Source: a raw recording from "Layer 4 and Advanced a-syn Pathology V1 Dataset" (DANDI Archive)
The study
The authors injected alpha-synuclein preformed fibrils, which seed Lewy-like aggregates, into mouse primary visual cortex (V1) and imaged neuronal calcium there in living mice 3-6 months later (layer 4) or 11-13 months later (advanced pathology).

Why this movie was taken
It is one of many runs collected to follow V1 activity. Live Scnn1a-Cre:GCaMP8s mouse 1778, 3 months after injection, 400 um deep; fibrils or control is not stated. The run is labelled DG, read as drifting gratings; stimulus times are not stored. Two-photon imaging of GCaMP8s, targeted mainly to layer 4 excitatory neurons; it brightens when they fire and does not label aggregates. Left: fluorescence, fixed contrast. Right: same field, dF/F against each pixel's 30th percentile in the clip, black 0% to white +58%; fine speckle is noise, embossed edges are tissue motion. The clip is 59.6 s, 150 frames 0.4 s apart, each averaging 4 raw frames (10 Hz), from raw frames 348-947 of 1500. Frames were rigidly aligned (largest shift 11 px), smoothed and downsized; bleaching is not corrected. Scale not recorded; view may be rotated or mirrored. Nobody chose the clip for its content, so it may be uneventful.

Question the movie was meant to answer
Which cells, if any, change in calcium signal during the run, when, and are the changes shared or separate?

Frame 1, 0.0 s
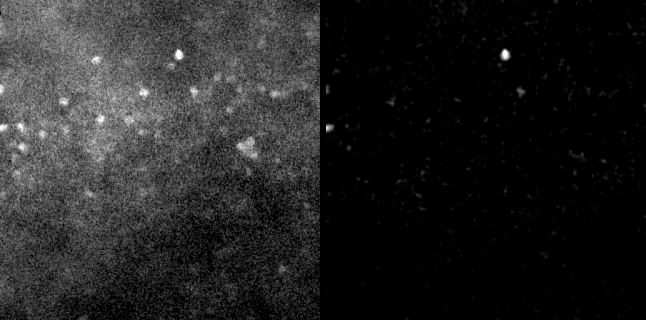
Excitatory neurons in layer 4 of visual cortex receive thalamic input, sharpen it through local recurrent excitation and inhibition, and pass it mainly to layer 2/3. When one fires, calcium enters through voltage-gated channels and binds GCaMP8s, which brightens quickly; pumps and buffers then clear the calcium, so the signal fades more slowly than it rises. Drifting gratings should drive cells tuned to the orientation or direction shown, so neighbours need not respond together. The run asks which cells are recruited and whether they act alone or jointly, in a cortex where alpha-synuclein fibrils, if this mouse received them, may have altered synapses or excitability.

The network is sparsely active now. A few dozen small somata stand out from a diffuse haze, probably labelled dendrites and axons plus out-of-focus light, which thins across one side, perhaps from weaker expression or vessel shadowing. One compact soma is far above its own baseline, so it has probably just fired a burst; another at the field's edge is also raised, and a nearby neuron faintly so. Most other visible cells, including a conspicuous lobed clump, are bright without a clear dF/F rise, reflecting resting fluorescence rather than current firing. One frame cannot show whether the active cells share a drive.

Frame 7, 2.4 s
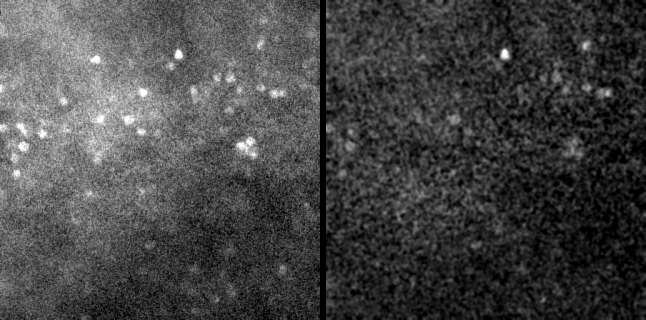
Layer 4 neurons are now being active in turn, above a weaker rise shared across the field. The strongly active soma stays far above baseline throughout, only slightly smaller in dF/F at the end. Because GCaMP8s clears fairly quickly, this probably means repeated firing rather than the tail of one burst. The edge neuron also stays raised to 2.0 s and has weakened by 2.4 s, while a nearby neuron in the same group rises from about 1.2 s, peaks near 2.0 s and is falling by 2.4 s, a brief separate transient. The faint neuron near the brightest one strengthens, then subsides as several cells farther along the band become modestly active.

The surrounding haze also rises, first by 0.4 s and again at 2.4 s, perhaps from neuropil activity shared across the network. A small focal shift could contribute, since several cells, including the lobed clump, look sharper together. That clump now resolves into neighbouring somata with a weak dF/F rise. Without stimulus times, visual drive and spontaneous activity cannot be separated.

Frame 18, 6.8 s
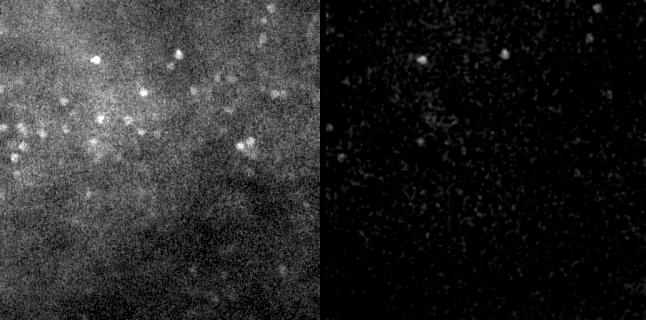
The layer 4 neurons are firing in separate, overlapping episodes, even where their somata touch, after one brief joint rise. At 2.8 to 3.2 s one clump member brightens together with several cells in the row at that end of the band, so these may share input. The first strongly active neuron stays high to 3.2 s, sinks to a little under half of its peak by 4.8 s, then rises sharply again by 6.0 s, most simply explained by a new burst. A second bright neuron climbs gradually from 3.2 s, stays raised through 6.0 s and then eases. In the edge group, one cell peaks near 3.6 s and its neighbour then takes over, strongly active from 4.0 to about 5.6 s and fading by 6.8 s, so the two fire in sequence rather than together. Within the clump, one member leads at 3.2 s and two others at 5.2 s, so these neighbours probably receive partly different inputs or have different tuning.

The haze falls across the field between 6.0 and 6.8 s, by a similar fraction in every part. Neuropil activity may have dropped, but so broad a fall could also reflect a focal shift or changed light absorption by blood, so it does not establish network-wide silencing.

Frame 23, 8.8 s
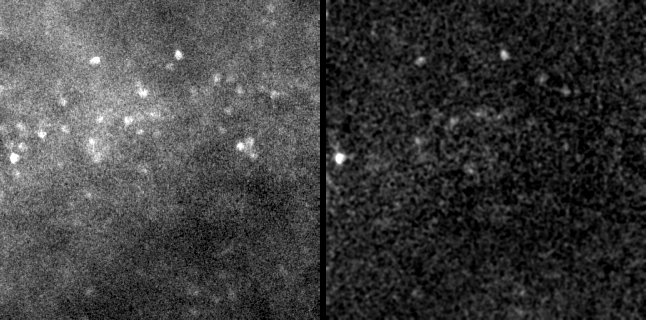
A layer 4 neuron in the group at the end of the band, opposite the lobed clump, now becomes the most active cell in view. Its GCaMP8s signal is only slightly raised at 6.8 s, climbs by 7.2 to 7.6 s, dips at 8.0 s and is high again by 8.4 to 8.8 s. This suggests two bursts close together; part of the higher level at 8.8 s comes from the haze rising around it. Its close neighbours do not follow, so its drive is probably its own.

The two bright neurons that were raised at 6.8 s both fall by 7.2 to 7.6 s. One is clearly active again from 8.0 s; the other recovers later and less. A few mid-band cells brighten weakly from 8.4 s.

The haze reaches a low at 7.6 s, then rises by about 15% everywhere by 8.8 s, even where few somata are visible. The aligned tissue stays in place, so sideways movement does not explain this; shared neuropil activity is a good candidate, and it may lift the weakest mid-band cells.

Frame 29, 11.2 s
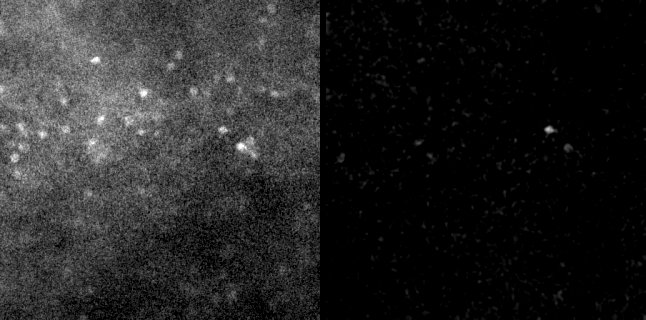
Activity in layer 4 passes from the end of the band to the lobed clump and a neuron beside it. The end neuron stays near its peak to 9.2 s, then dims steadily; it is still around half of its peak at 10.4 to 10.8 s and close to baseline only by about 11.2 s. That is slower than GCaMP8s alone should clear, so its firing probably tapers rather than stopping at once. Of the two bright neurons away from the band, one has subsided by 9.6 s while the other eases gradually.

One clump member and its separate neighbour rise abruptly together at 10.0 s, which suggests partly shared input at the onset. They then part: the clump member stays high at 10.4 s and fades, whereas the neighbour climbs to a peak around 10.8 s and remains the most active cell at 11.2 s, so it probably goes on firing alone.

The haze dips at 9.6 s, recovers, then falls from 10.8 s. Faint cells also appear beyond the band at 10.0 s, so a brief focal change may contribute to the weakest of these changes; the neighbour's rise persists despite the falling haze.

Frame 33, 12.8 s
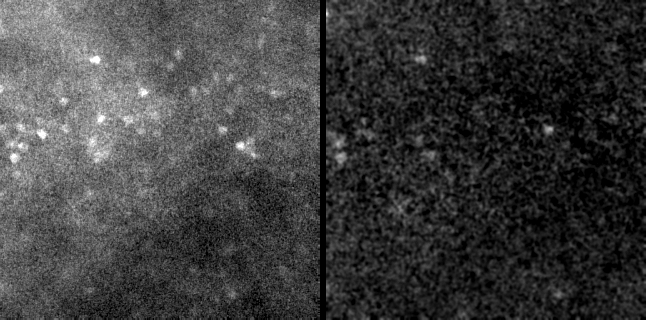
Firing in layer 4 now passes from the neuron beside the lobed clump to cells at the opposite end of the band. The clump's neighbour still stands out at 11.6 s, when the haze is at its lowest, then loses contrast through 12.8 s even as the haze recovers. Its firing has probably slowed, with calcium being cleared, although a late spike or two could be prolonging the tail.

In the end group, one neuron rises by 12.4 s and a close neighbour joins it clearly by 12.8 s. A bright, isolated neuron away from the band is slightly raised at 12.4 s and clearer at 12.8 s. This staggered overlap could reflect shared visual drive or recurrent input, but timing alone cannot show it.

The haze rises across the field from 12.0 to 12.4 s and stays up, while some faint cells and a clump member on the far side dim. A focal shift may therefore contribute, leaving the weakest mid-band rises uncertain.

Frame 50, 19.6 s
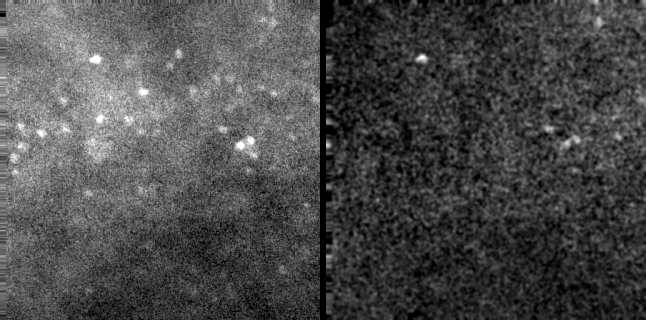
Layer 4 neurons at opposite ends of the band are active in the same short window around 15.2 s, but they begin and end separately. One edge-group cell has been firing since before this window opened and stays well above baseline until about 17.2 s, so repeated spiking is likely. Around it, at 14.4 to 15.2 s, a clump member, a cell in the nearby row and a few others rise together, a possible shared drive; the neuron beside the clump has by then returned near baseline at 14.0 s. The clump member has halved by 16.0 s, while a neuron next to the edge group, rising since 14.4 s, reaches its peak.

A different clump member is strongly active at 17.2 s and much weaker by 18.4 s, so touching neurons again take separate turns, probably through different tuning or inputs. The isolated bright neuron, modest at 16.0 s, is the most active cell at 19.6 s.

Two faint neighbouring cells at a far corner brighten briefly, one of them at 14.4 and again at 18.4 s. The haze also rises at 15.2 s, consistent with a shared network event. The brain is moving sideways, increasingly toward 19.6 s; alignment removes most of it, but the weak late clump rises are uncertain.

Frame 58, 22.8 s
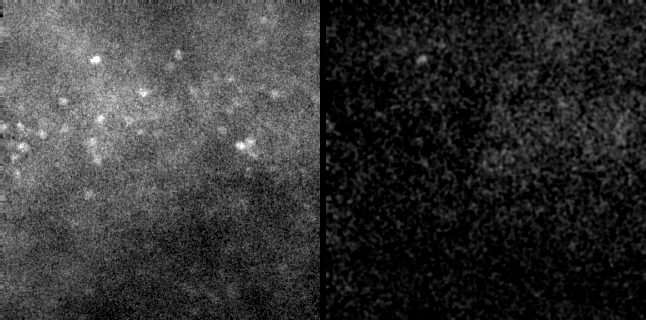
Layer 4 activity passes briefly from the isolated neuron to the lobed clump, then almost dies away as the brain makes its largest movement of the recording so far. The isolated neuron is still strongly active at 20.0 s and fades by about 21.2 s, consistent with a burst ending and calcium being cleared. The clump's weak rise, uncertain at 19.6 s, strengthens at 20.0 s in two touching members, with a smaller rise in the neuron beside them. One member fades sooner, while the other stands out through about 21.2 s, so shared input may have recruited them together, but their firing or calcium clearance differed.

By 22.4 s no cell is clearly active, and at 22.8 s only the isolated neuron is modestly raised again, probably by renewed firing.

The haze behaves differently on the two sides. On the clump's side it rises above the rest of the field at 20.0 s and is still about a tenth higher at 22.8 s, after the other side has sunk back; this regional signal is probably neuropil or out-of-focus activity. The displacement peaks near 21.2 s and then relaxes, blurring the clump, so a focal change may exaggerate the quiet among somata. The mouse may have moved, and arousal can alter V1 activity, but no behaviour is recorded.

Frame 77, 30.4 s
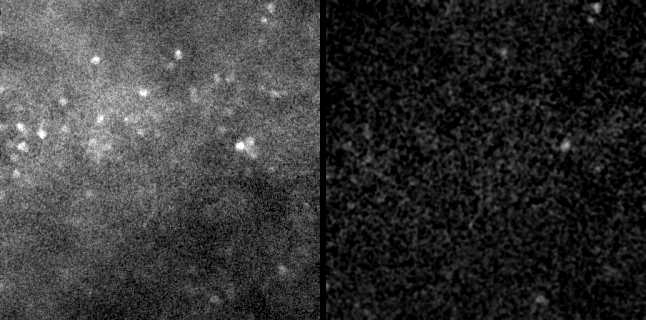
Layer 4 neurons resume firing after the lull, mostly as brief, separate transients. The isolated neuron stays modestly raised through 25.2 s and again at 28.0 s, suggesting intermittent spiking rather than one strong burst. At 26.4 s an edge-group cell is strongly active together with a previously inconspicuous neuron beyond the middle of the band. Both are near baseline by 28.0 s, when the neuron that dominated at the very start of the recording peaks again, having risen at 27.6 s. After little activity at 29.2 s, the brightest clump member rises at 30.0 to 30.4 s without its touching neighbours following, again favouring cell-specific drive.

Two adjacent cells at a far corner flare together at 26.4 and 30.4 s and nearly vanish in between. They also brightened at 10.4 and 18.4 s, and one of them at 14.4 s, so they keep returning at multiples of 4 s. So regular a rhythm is easier to explain by a repeating input, probably the visual stimulus cycle, than by random focal drift. Another faint soma, far from the band, has become visible by 29.6 s.

The clump-side haze stays raised to about 24.4 s, then evens out with the rest of the field, probably neuropil or out-of-focus activity subsiding.

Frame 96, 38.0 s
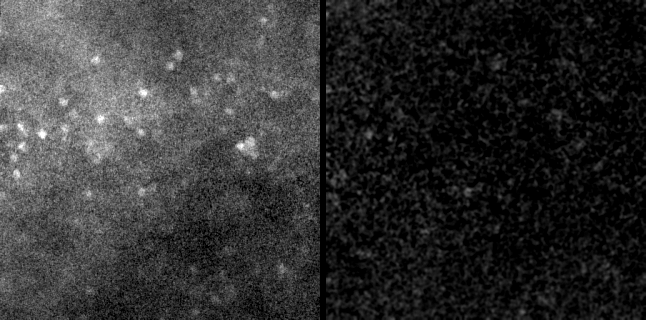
One clump member now sustains its activity while other layer 4 neurons fire briefly around it. It stays raised from 30.4 s, is strongest at 33.2 to 33.6 s and is near baseline by 35.6 s. GCaMP8s clears too fast for one burst to explain this, so repeated spiking is likely; its touching neighbours do not follow. An edge-group neuron, modestly raised at 31.6 s, fires hard at 32.4 to 32.8 s and is back near baseline by 34.4 s, overlapping the clump cell without matching its time course. The neuron that led at the start of the recording is raised again at 35.6 to 36.0 s, then a little-seen cell below mid-band at 36.8 s and a band neuron at about 37.2 s. All have mostly faded by 38.0 s.

The soma far from the band is raised over most of 31 to 36 s and strongest from 33.2 to 34.8 s, so it too probably fires repeatedly. The corner cells instead flare briefly at 34.4 s, 4 s after their last rise, so the two do not share a time course and drift alone explains them poorly.

The haze is low at 31.2 and 35.2 s and high at 33.2 and 36.8 s, the same in all parts of the field, perhaps neuropil activity following a repeating drive.

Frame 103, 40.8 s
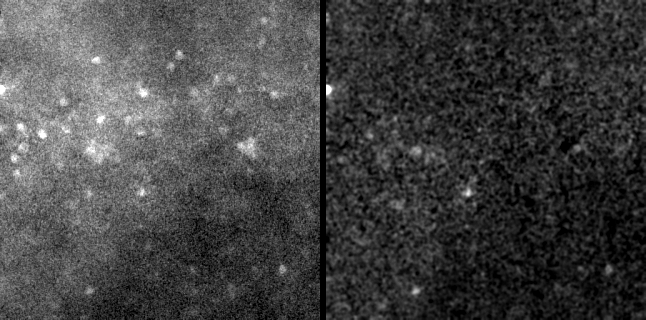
One layer 4 neuron, cut by the field's border next to the edge group, now fires strongly and persistently while the rest of the network stays sparse. It was visible but dim at 38.0 s, jumps far above baseline by 38.4 s and is still there at 40.8 s, which probably means sustained spiking. It rises while the haze is falling and without a shift of the tissue, so neither shared neuropil signal nor unmasking at the border explains the jump. Its signal reaches the top of the displayed dF/F range, so single bursts within the bout cannot be told apart. A nearby edge-group cell is modestly active at 38.4 to 38.8 s, then weakens.

The cell below mid-band, inactive at 38.8 s, climbs again from 40.0 s and is strongest at 40.8 s, probably a second bout of firing. A soma within the diffuse patch on the edge group's side becomes distinct at 40.8 s.

Two widely separated cells far from the band appear together at 40.0 s; one soon dims while the other persists, so their firing may differ. The haze, lowest at 39.6 s, is recovering and the lobed clump blurs, so a brief focal change may also contribute to both.

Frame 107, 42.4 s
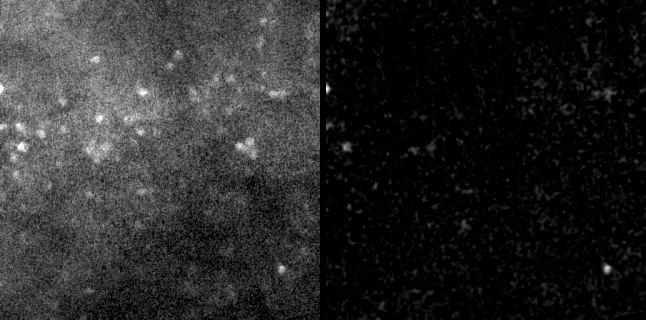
Layer 4 activity keeps passing between individual neurons, and the two cells far from the band now separate clearly. The one that had dimmed brightens from 41.2 s and stays strong to 42.4 s, while its former partner fades from 41.2 s and is near baseline by 42.4 s. These opposite courses favour separate firing over focal drift alone, although a tilted focal shift could still contribute.

The border neuron remains far above baseline throughout, again suggesting sustained spiking; its smaller dF/F at 42.4 s follows the fall of the haze, because its contrast against the surrounding tissue does not drop. The soma in the diffuse patch peaks around 41.2 to 41.6 s and then fades, as does the cell below mid-band, probably as firing slows and calcium is cleared. An edge-group neuron rises abruptly at 42.0 s without its close neighbours.

The haze falls steeply at 42.4 s over all of the field, while the tissue stays in register. This exaggerates the final quiet in dF/F, but the far cell stands out despite it.

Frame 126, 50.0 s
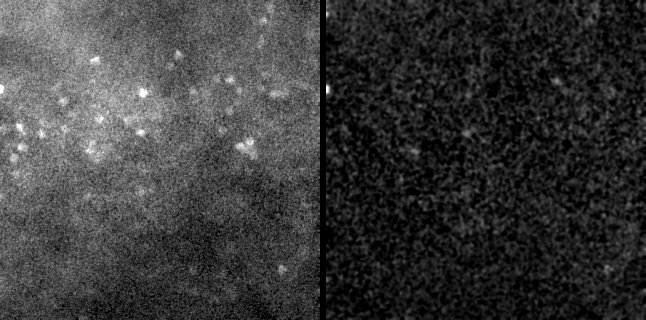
Several layer 4 neurons now become active together, the broadest joint recruitment so far. Within a single 0.4 s step, at 43.2 s, a bright neuron midway between the edge group and the lobed clump jumps far above baseline along with a companion in the band, two cells on the band's dimmer side, the diffuse patch and, weakly, a clump member. So tight an onset suggests a shared visual or recurrent drive. The surrounding haze is still low, so neuropil signal alone cannot explain it; a focal change could contribute, but fixed fine detail in the tissue between active cells stays much the same. The neuron that led at the start of the recording joins later, peaking at 44.4 s.

The cells then diverge. The bright neuron declines unevenly, with a second rise at 46.0 to 46.4 s, while its companion is strongest near 46.8 s and a soma in the patch stays raised through 48.8 s, probably by repeated spiking. The two dimmer-side cells fade and return together at 46.8 to 47.6 s, suggesting common input. A cell in the row toward the clump fires briefly near 49.2 s, and by 50.0 s only faint traces remain in most cells.

The far cell is weaker at 43.6 s and clearly active again at 46.4 s. The border neuron stays far above baseline throughout, so its drive appears separate.

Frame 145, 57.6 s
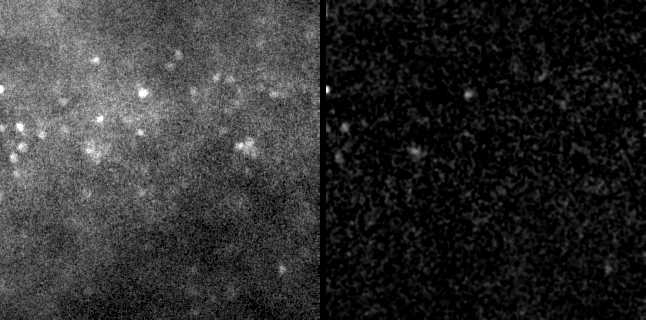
The bright layer 4 neuron midway between the edge group and the lobed clump now takes the lead with a second, longer bout of firing. It is low at 50.0 s, begins to rise at 51.2 s while the surrounding haze falls, is strongest at 54.0 to 54.4 s and stays high through 56.4 s before dimming by 57.6 s. GCaMP8s clears too fast for one burst to explain this, so repeated spiking is likely, from a strong visual or recurrent drive.

Edge-group cells take turns beside it. One fires at 54.0 to 54.4 s, together with the midway neuron's peak and some cells in the row toward the clump, so these may share input. Another jumps at 55.6 s and peaks at 56.0 s, and a third rises briefly at 57.2 s. The band companion is strongest at 54.8 to 55.6 s, when the far cell is also modestly raised, so the earlier joint recruitment is not simply repeated. The diffuse patch stays raised through most of the interval.

The border neuron remains high throughout; its smaller dF/F at 51.2 s follows the haze. The haze reaches lows at 51.2 and 55.2 s, 4 s apart, and recovers after each, without matching the midway neuron's course. One corner cell brightens again near 50.4 s.

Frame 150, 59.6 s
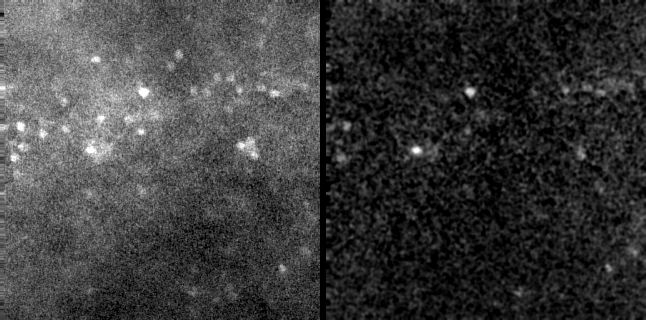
Two layer 4 neurons, the midway cell and a soma in the diffuse patch, now become active together. Both are modest at 58.0 s, strengthen by 58.4 s and are far above baseline by 59.2 s; the patch soma is strongest at 59.6 s. Renewed spiking is likely in both, since they begin to rise while the haze falls to its low at 58.8 s. Shared input is plausible, but their earlier courses differed. One edge-group cell is clearest at 58.8 s and then weakens, without its neighbours matching it.

The haze rises sharply by 59.6 s as the brain shifts sideways, so the weak late rises in a row of band cells and one clump member are uncertain. The border neuron, still high at 59.2 s, is lost to that shift, not shown to fall silent.

Across the clip, recruitment was sparse and mostly cell by cell, with brief joint episodes. Two signals do keep time: the haze falls and recovers on a 4 s cycle, and one corner cell brightens at the same point of most cycles. This probably reflects the grating sequence, but without stimulus times no response can be assigned to a particular grating, nor can any fibril effect be judged.

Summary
Layer 4 excitatory neurons turn thalamic and recurrent input into spikes. Each burst lets in calcium that brightens GCaMP8s, and the signal fades as the calcium is cleared. Over this minute the population fired sparsely, with the lead passing from cell to cell. One neuron away from the band was far above baseline at 0.0 s and fired again by 6.0 s and at 28.0 s. A cell at the band's end led at 8.8 s, and the lobed clump's neighbour by 10.8 to 11.2 s. An end cell then stayed active from about 12.4 to 17.2 s, overlapping a clump member at the opposite end near 15.2 s, and the isolated neuron led at 19.6 s. Activity almost stopped at 22.4 s, just after the brain's largest movement, then resumed as mostly separate transients. A border neuron jumped at 38.4 s and stayed high until motion hid it after 59.2 s, and a far cell was strong at 42.4 s. The broadest joint recruitment came in one step at 43.2 s. The midway neuron had a long bout that peaked near 54.0 s, then rose with a soma in the diffuse patch at 59.2 s. Beneath these events the haze rose and fell on a 4 s cycle across the whole field.

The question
The movie answers this partly. It shows clearly that individual neurons change and when: the bright neuron at 0.0 s, the clump's neighbour at 11.2 s, the far cell at 42.4 s, and the midway neuron and patch soma at 59.6 s each stand well above a quieter surround. Most somatic changes are separate, since neighbours and touching clump members usually follow different courses. Joint episodes are few: row cells with a clump member near 3 s, the clump and its neighbour at 10.0 s, and six or so sites at 43.2 s, which could reflect common input. Slow focal drift is small, since detail between active cells stays stable, but brief motion affects weak cells, most around 20 to 22 s. What is shared by all is the haze: it dips by roughly a tenth every 4 s, for example at 27.2, 31.2, 35.2, 39.6, 51.2 and 55.2 s. The same period appears in four other grating runs of this dataset, and not in a spontaneous run, so it probably follows the stimulus cycle. The somata as a group do not follow it detectably. No response can be assigned to a particular grating, and no fibril effect can be judged.

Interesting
1. The haze keeps a 4 s rhythm, the same fraction in every part of the field, while most somata do not. In layer 2/3 of mouse V1, neuropil responses to gratings are more reliable than those of nearby somata and are coherent over at least 200 µm [PMC5519560], so stimulus-driven neuropil is the likely source. Light absorption by blood or stimulus-locked focus changes are not excluded; light leaking from the screen fits less well, because the change mostly scales with local brightness. Confidence is moderate. Align the run to logged gratings and compare with a calcium-insensitive fluorophore and soma-targeted GCaMP.

2. One faint corner cell brightens at the same point of most cycles (10.4, 14.4, 18.4, 26.4, 30.4, 34.4, 38.4, 42.4, 46.4 and 50.4 s), as the haze is about to fall; its neighbour often joins. It may respond to most gratings, or to their end. Confidence is moderate for the rhythm, low for the cause. Test it with randomised gratings and blank trials.

3. The border neuron kept a high signal for about 20 s while others fired briefly. This could mean sustained spiking, unusual excitability or slow calcium clearance. It was visible and dim just before, so it did not simply drift into view, but the field's edge cuts it and its dF/F sits at the display's ceiling. Confidence is low. Recentre on it, image faster and record its spikes electrically, with and without gratings.

4. Touching clump members took turns, at 3.2 and 5.2 s and again at 15.2 and 17.2 s. This fits the diverse tuning of neighbours in mouse V1, where nearby cells are only weakly more alike [PMC4974656]. Confidence is moderate, since small focal shifts could favour one member. Map each cell's tuning with logged stimuli and a static red marker.

